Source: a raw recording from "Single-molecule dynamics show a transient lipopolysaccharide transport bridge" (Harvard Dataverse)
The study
The authors film single dye-labelled subunits of the LPS transport machine (LptA, B, C, D or E), which carries LPS from the inner to the outer membrane, in bacteria (inferred to be live Escherichia coli), under several inductions or drug treatments, each with controls.

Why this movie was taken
It is one of several recordings of labelled LptB, the cytoplasmic ATPase of the inner-membrane complex, in cells with an arabinose-inducible LptC-LptA fusion; here induced (concentration unknown), with uninduced controls filmed separately. Yellow to white: LptB (label inferred from strain number; dye unknown), by TIRF, which lights only the cell side next to the coverslip. Blue: cell bodies from one phase-contrast still taken about 24 s earlier and repeated in every frame; it cannot show change and may be offset. 150 frames, 0.10 s apart (0 to 15.2 s), the start of a 41 s recording; no stimulus during filming. Spot-rich 30.7 µm crop, 0.080 µm per pixel, smoothed, background subtracted, fixed contrast; no bleach or drift correction. Spots may vanish by bleaching, blinking or leaving the lit zone; some may be dye on the glass. Brightness and spot counts are not comparable between movies.

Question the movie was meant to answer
How do individual LptB spots behave, staying in place or moving, when the LptC-LptA fusion is induced?

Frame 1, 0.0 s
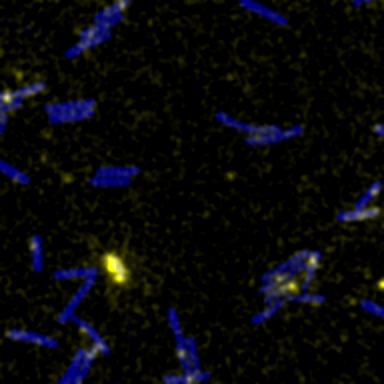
LptB is the motor of the LPS export machine. In work elsewhere, two LptB subunits sit on the cytoplasmic face of the inner membrane under LptF and LptG, and use ATP to pull LPS out of that membrane and push it up through LptC. LptA then carries it across the periplasm to LptD and LptE in the outer membrane. A complex bridged to the outer membrane should be held nearly still, because outer membrane proteins barely diffuse; an unbridged complex should wander in the inner membrane. LptB motion can therefore hint at whether the bridge is assembled. The induced LptC-LptA fusion joins the first two periplasmic parts, and could favour, stabilise or disturb bridging.

At the start, the rod-shaped cells carry sparse, uneven LptB: the crowded cluster holds several spots, a few other cells show one or two, and many are nearly dark, as expected if only some subunits carry dye and only the coverslip-facing side is lit. One short, cell-sized body is far too bright for single molecules; it is probably a heavily labelled, perhaps damaged, cell, or a dye aggregate. Faint spots away from cells are probably dye on the glass. One frame cannot separate held from diffusing LptB.

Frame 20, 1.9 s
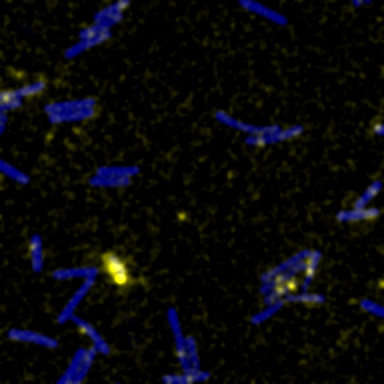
LptB appears to be in two states: some molecules are held, others move. In the crowded cluster, one bright LptB spot stays in place to within about 0.1 µm for the whole 1.9 s, and steady spots also persist in the cell at the left edge and in the lower group. A freely diffusing inner-membrane protein would typically wander several tenths of a micron in this time, so these LptB molecules are probably anchored, as bridging to the outer membrane would do, although immobility alone does not prove a bridge. In the curved group, an LptB spot shifts by about 0.4 µm in the first second and then stays, as a molecule being captured would, though one dye replacing another would look similar.

In the narrow cell of the same cluster, LptB is at the tip until 1.2 s, then lies progressively farther along the side, about 0.8 µm between 1.3 and 1.9 s. This is probably a mobile, unbridged molecule, although different molecules blinking in turn could imitate it.

The over-bright body rearranges its bright patches, which favours a heavily labelled cell over a rigid dye aggregate. A spot newly present away from any cell is probably stray dye on the glass.

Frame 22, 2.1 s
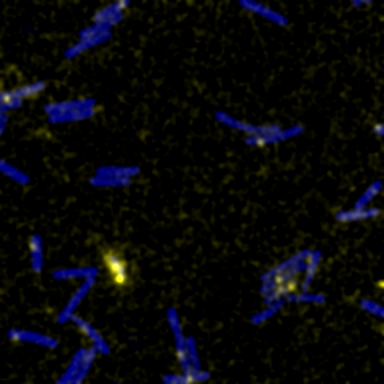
LptB keeps its two kinds of behaviour over these 0.2 s. The bright LptB spot in the crowded cluster dims but does not measurably move, and spots in the left-edge cell, the lower group and near one pole of the short upright cell also stay put. This fits continued anchoring, though so short an interval adds little: a slowly diffusing LptB could also shift too little to detect.

In the narrow cell, the two LptB signals along its side are still visible at 2.0 s and have almost gone 0.1 s later, with no clear spot appearing elsewhere in the cell. That loss could be bleaching, blinking or exit from the lit zone, so it is not evidence that a complex came apart.

The over-bright body dims while its main patches stay in place, so its earlier rearrangement may have been flicker, weakening the case against an aggregate. The off-cell spot fades within 0.2 s, consistent with stray dye.

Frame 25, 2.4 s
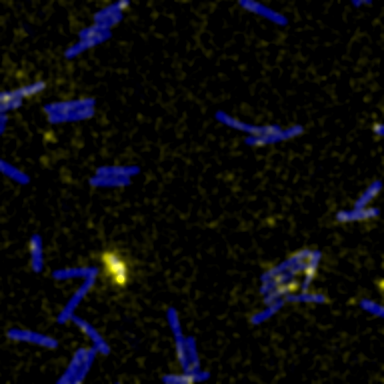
LptB signal returns in the narrow cell of the crowded cluster: signal strengthens near its tip and along its side by 2.3 s, and a clear spot stands on the side at 2.4 s. The earlier loss therefore did not leave the cell without fluorescent LptB. A dye may have recovered from a blink, or a mobile LptB may have slowed or come back into the lit zone; because the signal was too weak to follow through the dip, it may also be a different molecule.

In the same cluster, the bright LptB spot still holds its place while its neighbour dims, so continued anchoring remains plausible. LptB spots in the left-edge cell, the lower group and the curved group also weaken but remain visible at their sites. Dips of this size recur from frame to frame in steady spots, so they show neither bleaching nor release.

In the over-bright body, one end stays fixed while patches elsewhere change between frames. Many flickering dyes could do this in either a cell or an aggregate.

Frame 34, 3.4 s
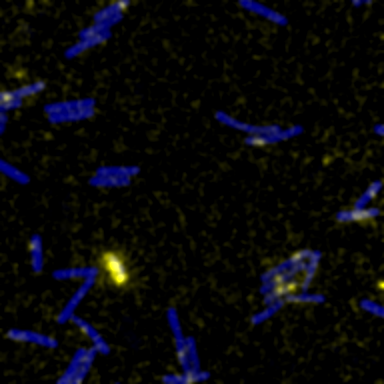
LptB keeps both behaviours, and the held molecules are now easier to recognise. In the crowded cluster the bright LptB spot stays put for the whole second with two steadier, dimmer neighbours beside it, as anchored complexes would be. In the curved group LptB remains at one place, dim in some frames but not lost, which fits a held molecule.

The narrow cell's side spot is bright at 2.7 s and much weaker by 2.8 s, while weak signal appears at the far end of the cell from 2.6 s and is clearest at 3.0 s. Because both sites are lit together for several frames, more than one LptB is probably present, and no single path links them. Bleaching, blinking or fast movement could each explain the drop on the side.

In the lower cell of the V-shaped pair, LptB signal is spread along most of the cell, with no spot that lasts from frame to frame. This probably reports LptB moving faster than each exposure can follow, perhaps in unbridged complexes or not bound to LptF and LptG, but several overlapping molecules could look the same.

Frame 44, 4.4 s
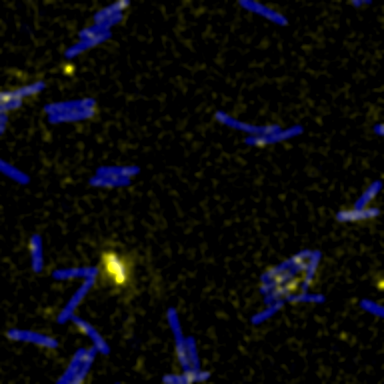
LptB in the narrow cell now behaves like a followable, mobile molecule. It is bright on the side at 3.7 s, stretches along it at 3.9 s, and by 4.4 s lies nearer the far end of the cell, about 1.2 µm farther on in 0.7 s. It weakens on the way, so its identity is not certain, but the ordered positions favour motion over dyes lighting at random. LptB this free is probably not tied to the outer membrane.

Other LptB remains held. In the curved group, the left-edge cell, the pole of the short upright cell and low in the crowded cluster, LptB keeps its position in every frame while its brightness varies. Anchoring through a bridge would do this, but dye stuck on the glass beneath a cell would look the same.

In the lower cell of the V-shaped pair, LptB signal stays spread along the cell, as expected if mobile LptB blurs within each exposure.

A bright off-cell spot present only at 4.4 s is probably stray dye.

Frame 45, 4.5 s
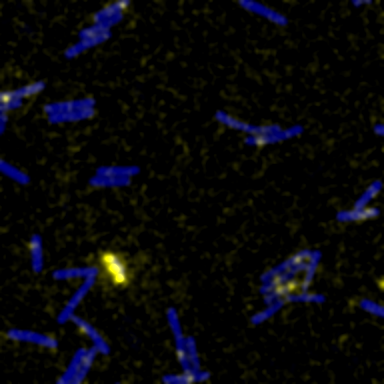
LptB in the lower cell of the V-shaped pair remains diffuse. Its signal lies along most of the cell at 4.4 s and looks stronger toward one end 0.1 s later, but fluctuations of this size occur in every frame of this cell, and also in spots that never move, so one such change cannot be read as transport. The spread-out signal itself still suggests LptB that moves too fast to form a spot, either in unbridged complexes or loose in the cytoplasm, or several overlapping molecules.

Elsewhere LptB stays held: spots in the curved group, the left-edge cell, the lower group, the short upright cell's pole and low in the crowded cluster keep their places, though 0.1 s is too short to strengthen the case for bridging.

The bright off-cell spot near the upper-left cells is gone after one frame, as expected of stray dye touching the glass or passing close to it. It was never on a cell, so it says nothing about LptB.

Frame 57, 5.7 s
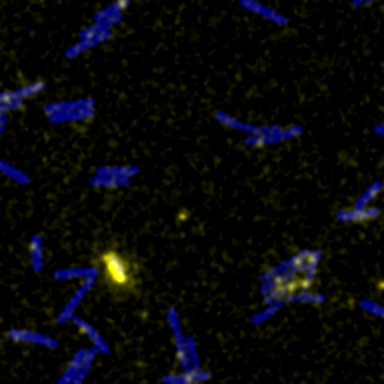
LptB in the narrow cell reaches the end away from the tip and pauses there. Its spot arrives by 4.6 s, stays until about 5.1 s, is displaced back along the cell by about 0.3 µm at 5.2 s, weakens, and is seen again at the far end from 5.5 s. A mobile LptB exploring the cell with short stops would do this better than an anchored complex, although a second molecule could supply the later signal. Close by, the bright LptB spot low in the cluster keeps its place throughout, as an anchored and perhaps bridged complex would, and so does LptB in the left-edge cell.

In the lower cell of the V-shaped pair, a weak LptB spot stands near one end from about 4.8 to 5.2 s and then merges into diffuse signal, perhaps a brief capture.

An off-cell spot offers a useful comparison: it is faint at 4.7 s, weak on and off afterwards, then bright at 5.7 s, always at one place. Probably stray dye stuck to the glass, it shows that fixed, flickering signal does not require anchoring in a cell, so blinking in place alone cannot establish bridging.

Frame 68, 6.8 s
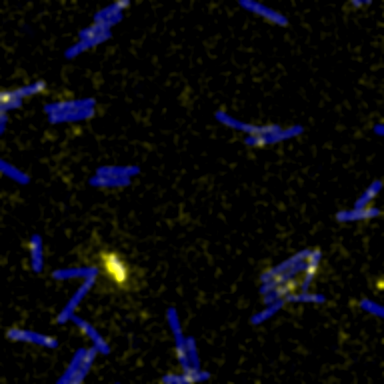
LptB in the narrow cell changes from wandering to holding. Signal lies near the tip at 5.7 s, shifts toward the side between 5.9 and 6.1 s, and from 6.3 s stays at one place on the side. There it roughly doubles in brightness at 6.6 s without moving. A mobile LptB captured by a stable site, for example LptF and LptG in a bridged complex, would give this sequence; a second labelled LptB then arriving or lighting up could double the signal, since each complex holds two. Different dyes switching on remain possible.

In the neighbouring cell along the cluster's upper edge, an LptB spot moves about 0.8 µm between 5.7 and 6.1 s, stops for about 0.3 s and disappears by 6.5 s, by bleaching, blinking or leaving the lit zone.

Other LptB remains held: in the curved group, low in the cluster and in the left-edge cell, spots stay at their sites in every frame, and their brightness changes are too small to show blinking. LptB in the lower cell of the V-shaped pair stays diffuse.

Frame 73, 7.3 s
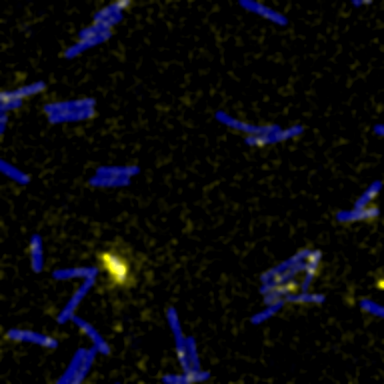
LptB on the side of the narrow cell keeps its hold. Its spot is bright through 7.0 s and drops to about half by 7.1 s, but it remains at the same place through 7.3 s. The fall back to its earlier level suits one of two labelled LptB molecules bleaching, blinking or leaving while the other stays. Signal near the tip, already present at 6.8 s, strengthens from 7.1 s; it could be the molecule that left, but no path links the sites, and a different dye would look the same.

The other held LptB persists: the bright spot low in the cluster, the curved-group spot, the pole spot of the short upright cell and the spot in the left-edge cell keep their places. Anchoring is still plausible. A spot beyond the outlined right-hand cells is equally steady, but it lies at the border of the view, where a cell just outside cannot be excluded, so it is a poor test of stuck dye.

In the isolated lower-left cell, an LptB spot stands near one pole from 6.7 to 7.3 s. LptB signal in the lower V-shaped cell remains spread and variable.

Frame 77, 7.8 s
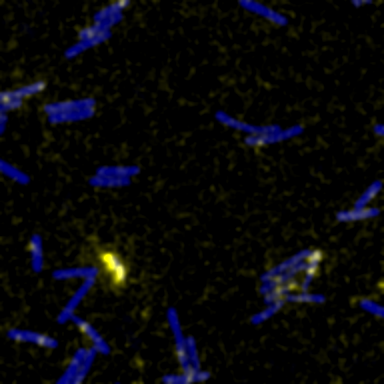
LptB in the isolated lower-left cell, below the bright body, gives the clearest sign so far of a followable, mobile molecule. Its spot stands near one pole at 7.3 s and lies progressively farther inward in successive frames, about 0.6 to 0.7 µm by 7.8 s. That is compatible with LptB not tethered to the outer membrane, though it is far for a large membrane complex in half a second, so free or briefly bound LptB is possible. One short path cannot decide, and neighbouring dyes flickering in sequence could imitate it.

In the narrow cell, LptB brightens at the tip by 7.4 s and stays there through 7.8 s, while the side spot remains in place as before. Two sites in one cell are therefore occupied together, so the tip signal is not the side molecule having moved.

The held population persists. The low-cluster spot keeps its place although it is dimmer at 7.8 s, and LptB in the curved group stays where it was.

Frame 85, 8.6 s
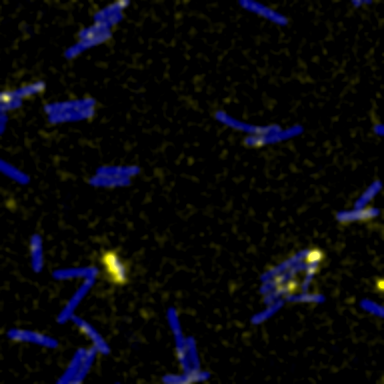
LptB at the tip of the narrow cell now looks held rather than briefly paused: signal stays there throughout these 0.8 s, extending the stay since 7.4 s to about 1.2 s. The tip brightens abruptly from 8.3 s, and its centre then lies about 0.2 µm closer to the neighbouring cell, whose end meets it there. That displacement favours a second labelled LptB lighting up beside the first, perhaps in the neighbouring cell, over one dye simply becoming brighter. The side spot is still present throughout, so it did not move to the tip.

LptB low in the cluster, in the curved group and in the left-edge cell keeps its place. The mobile LptB in the lower-left cell slows after 8.0 s and fades over the next half second, so its track ends without showing a lasting capture. A steady spot at the border of the view also jumps in brightness at 8.3 s, so such jumps alone cannot be read as complex assembly.

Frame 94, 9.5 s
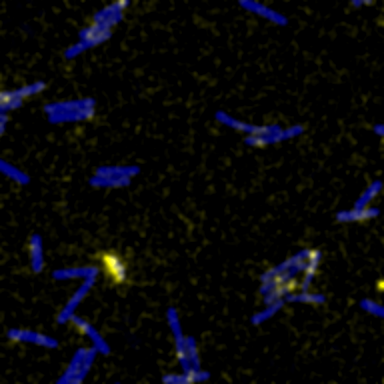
LptB at the tip of the narrow cell loses its extra brightness but still looks held. The tip spot drops sharply by 8.8 s, partly recovers at 8.9 s, then stays at the same place, weaker, through 9.5 s, extending its hold to about 2 s. The surge was therefore short-lived: a second labelled LptB may have visited an occupied site, or one dye flickered. No LptB spot is seen leaving, so the drop does not show a complex coming apart.

LptB on the side of that cell also keeps its place in every frame, as it has since 6.3 s, a hold of more than 3 s. Both spots could be anchored LptB, perhaps in bridged complexes, although dye on the glass remains possible.

LptB low in the cluster, in the left-edge cell and in the curved group persists, with brightness changes too small to show bleaching. In the lower V-shaped cell, a weak LptB spot stands near one end from 8.9 to 9.2 s, at about the place where one paused at 4.8 to 5.2 s, then returns to diffuse signal. A repeated stop at one site hints at a place where mobile LptB binds briefly.

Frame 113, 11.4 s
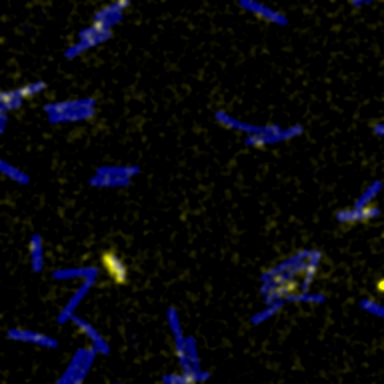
LptB becomes newly held in two cells. In the left-edge cell, a spot builds up along the arm from about 10.1 s, is clear by 10.6 s and stays within about 0.1 µm through 11.4 s, beside the older fixed spot. Separate signal at the pole flashes at 11.1 s while the arm spot remains, so two molecules are present and nothing needs to cross between them. In the lower V-shaped cell, the diffuse signal gives way from 10.4 s to a lasting LptB spot near one end, at the place where weaker spots had stood briefly before. Capture of mobile LptB by a fixed partner, perhaps LptF and LptG in a bridged complex, would do this; a dye switching on in an already anchored molecule is the main alternative.

LptB at the tip of the narrow cell weakens sharply by 9.7 s and is faint or absent by 11.4 s, while LptB on its side stays and is brighter from 10.7 to 11.1 s. No path joins the two sites, so bleaching or blinking at the tip explains this as well as release.

LptB low in the cluster and in the curved group remains held, still compatible with bridging.

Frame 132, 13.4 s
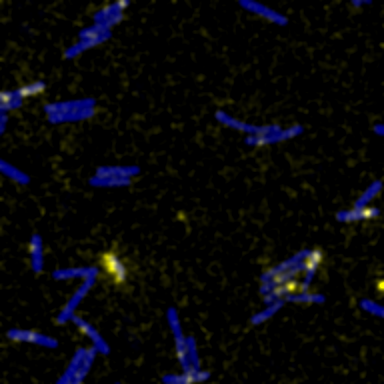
LptB stays captured at the two new sites. In the lower V-shaped cell, the spot near one end is present in every frame, brightest at 11.7 to 12.2 s and again at 13.4 s; in the left-edge cell, the arm spot stays beside the older inner spot, with weaker signal at the pole coming and going. Stays of 3 s at places where signal had been diffuse or brief suggest binding to a fixed partner, perhaps LptF and LptG in a bridged complex, although a newly lit dye on an anchored molecule would look alike.

LptB is seen again at the narrow cell's tip: signal returns by 11.9 s and is clear through 13.4 s. A held molecule that blinked, or a second LptB occupying the site, could explain it. The side spot shifts about 0.3 µm toward the tip near 12.7 s and stays there, so it is not as firmly fixed as LptB low in the cluster or in the curved group.

In the isolated lower-left cell, an LptB spot visible since 11.6 s wanders slowly inward, about 0.6 µm between 12.2 and 13.3 s, as an unbridged membrane complex could. An off-cell spot flickering in one place, brightest at 13.1 s, shows again that returning to a site does not prove bridging.

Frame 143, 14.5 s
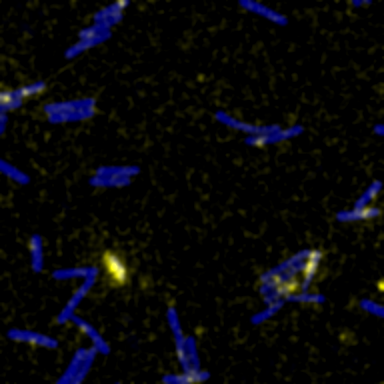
LptB at the captured site of the lower V-shaped cell weakens without leaving. Its spot is bright through 13.8 s, drops from 13.9 s, and at 14.5 s is dimmer but still in place. Loss of one of several labelled molecules, bleaching or movement out of the lit zone would each do this, so it does not show release from a bridge. The arm spot in the left-edge cell is unchanged after 4 s.

In the narrow cell, tip and side spots persist, and the side spot is brighter and drawn out along the cell by 14.5 s. LptB moving during the exposure, or extra dyes lighting beside a held one, could produce this; no single path links them.

LptB in the isolated lower-left cell stops its inward drift and keeps within about 0.2 µm. LptB in the curved group and low in the cluster stays in place, still compatible with anchoring.

In the over-bright body, peak signal shifts from one end toward the middle and other end by 14.1 s. That favours mobile dye inside a heavily labelled cell, though a flickering or tilting aggregate remains possible.

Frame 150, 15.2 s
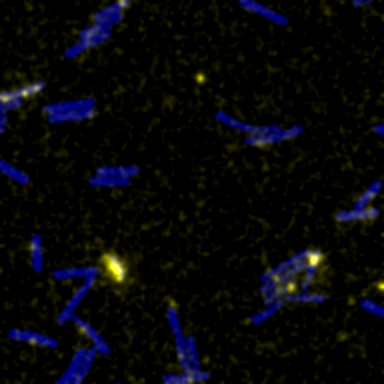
LptB in the narrow cell leaves the side for the tip. The side spot, occupied since 6.3 s though not perfectly still, is compact at 14.9 s, lies closer to the tip at 15.0 s, and by 15.1 s the side is empty while the tip brightens: about 0.6 µm in 0.2 to 0.3 s. Release of a held LptB and its recapture near the tip would give this sequence. A side dye fading as a tip dye lights would too, and that speed is high for a membrane complex.

LptB in the lower V-shaped cell also loses its captured spot, which fades in place after about 14.8 s and no longer stands out at 15.2 s, leaving spread signal. With no path away, bleaching or blinking is as likely as release. The arm spot in the left-edge cell persists, now about 5 s old, and LptB low in the cluster and in the curved group holds its place, still compatible with bridging.

Over these 15 s, with the fusion induced, held and probably mobile LptB coexist, and single sites change between the two. Off-cell spots flickering in place, one bright at 15.2 s, and the lack of an uninduced comparison within this movie leave bridging and the fusion's effect unresolved.

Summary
LptB is the ATPase that powers LPS extraction from the inner membrane. In work elsewhere it acts under LptF and LptG, while LptC and LptA carry LPS toward LptD and LptE. A complex bridged to the nearly immobile outer membrane should stay put, as the inner-membrane protein TolA does when a colicin couples it to outer membrane proteins (PMC5852019); unbridged LptB should wander.

With the fusion induced, LptB stays at several sites throughout. Low in the crowded cluster, in the left-edge cell, in the lower group and at the pole of the short upright cell it is seen in every frame, and in the curved group in every frame after 1 s. These spots scatter by only about 0.04 µm, and the scatter does not grow over 2 s. Other LptB moves: along the narrow cell (1.3–1.9 s and 3.7–4.6 s) and in the lower-left cell (about 0.7 µm inward at 7.3–8.0 s, then a slower drift at 12.2–13.3 s).

Some sites also change state. LptB settles on the narrow cell's side at 6.3 s and remains there, with a small shift, until 14.9 s, when signal passes to the tip. A spot forms in the left-edge cell's arm from about 10.1 s and lasts to the end. In the lower V-shaped cell diffuse signal is replaced by a spot from 10.4 to about 15 s.

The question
The movie answers it partly. Under induction some LptB spots are immobile for all 15 s, others move over tenths of a micron within a second, and a few sites go from mobile or diffuse signal to holds of about 5 to 9 s. Held and probably mobile LptB therefore coexist, and capture probably occurs during filming.

The mobile part is less certain, because neighbouring dyes lighting in turn could mimic motion. Nor does immobility prove bridging: dye stuck on the glass also stays in place and flickers, as off-cell spots show. Two uninduced recordings likewise contain sites occupied almost throughout and others occupied only briefly, so long holds do not depend on inducing the fusion. Because spot counts are not comparable between movies, these recordings cannot show whether the fusion changed the held fraction or residence times.

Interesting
The long hold on the narrow cell's side may be a capture and release of LptB. Its signal doubles at 6.6 s and falls back at 7.1 s without moving, as expected if a second labelled subunit joins and is lost or bleaches, since each complex contains two LptB. Confidence is low to moderate. Labelling LptB and LptF in two colours, and measuring blinking in fixed cells, would separate binding from dye behaviour.

LptB may also exist as a fast or loosely bound pool. Until 10.4 s the lower V-shaped cell mostly carries diffuse signal with no lasting spot, then signal concentrates at a place where weak spots had stood at 4.8–5.2 s and 8.9–9.2 s. Its frame-to-frame changes are no larger than those of immobile spots, so they do not measure speed. Confidence is low. Millisecond stroboscopic tracking, with LptF and LptG depleted or overproduced, would test it.

Some recurrent signal lies near cell ends, as in the short upright cell and the narrow cell's tip (7.4–9.6 s and again from 11.9 s). Poles might retain complexes because old outer membrane persists there, but most held sites are not polar. Confidence is low. Mapping many tracks onto simultaneously imaged outlines, with pole age known, would test it.

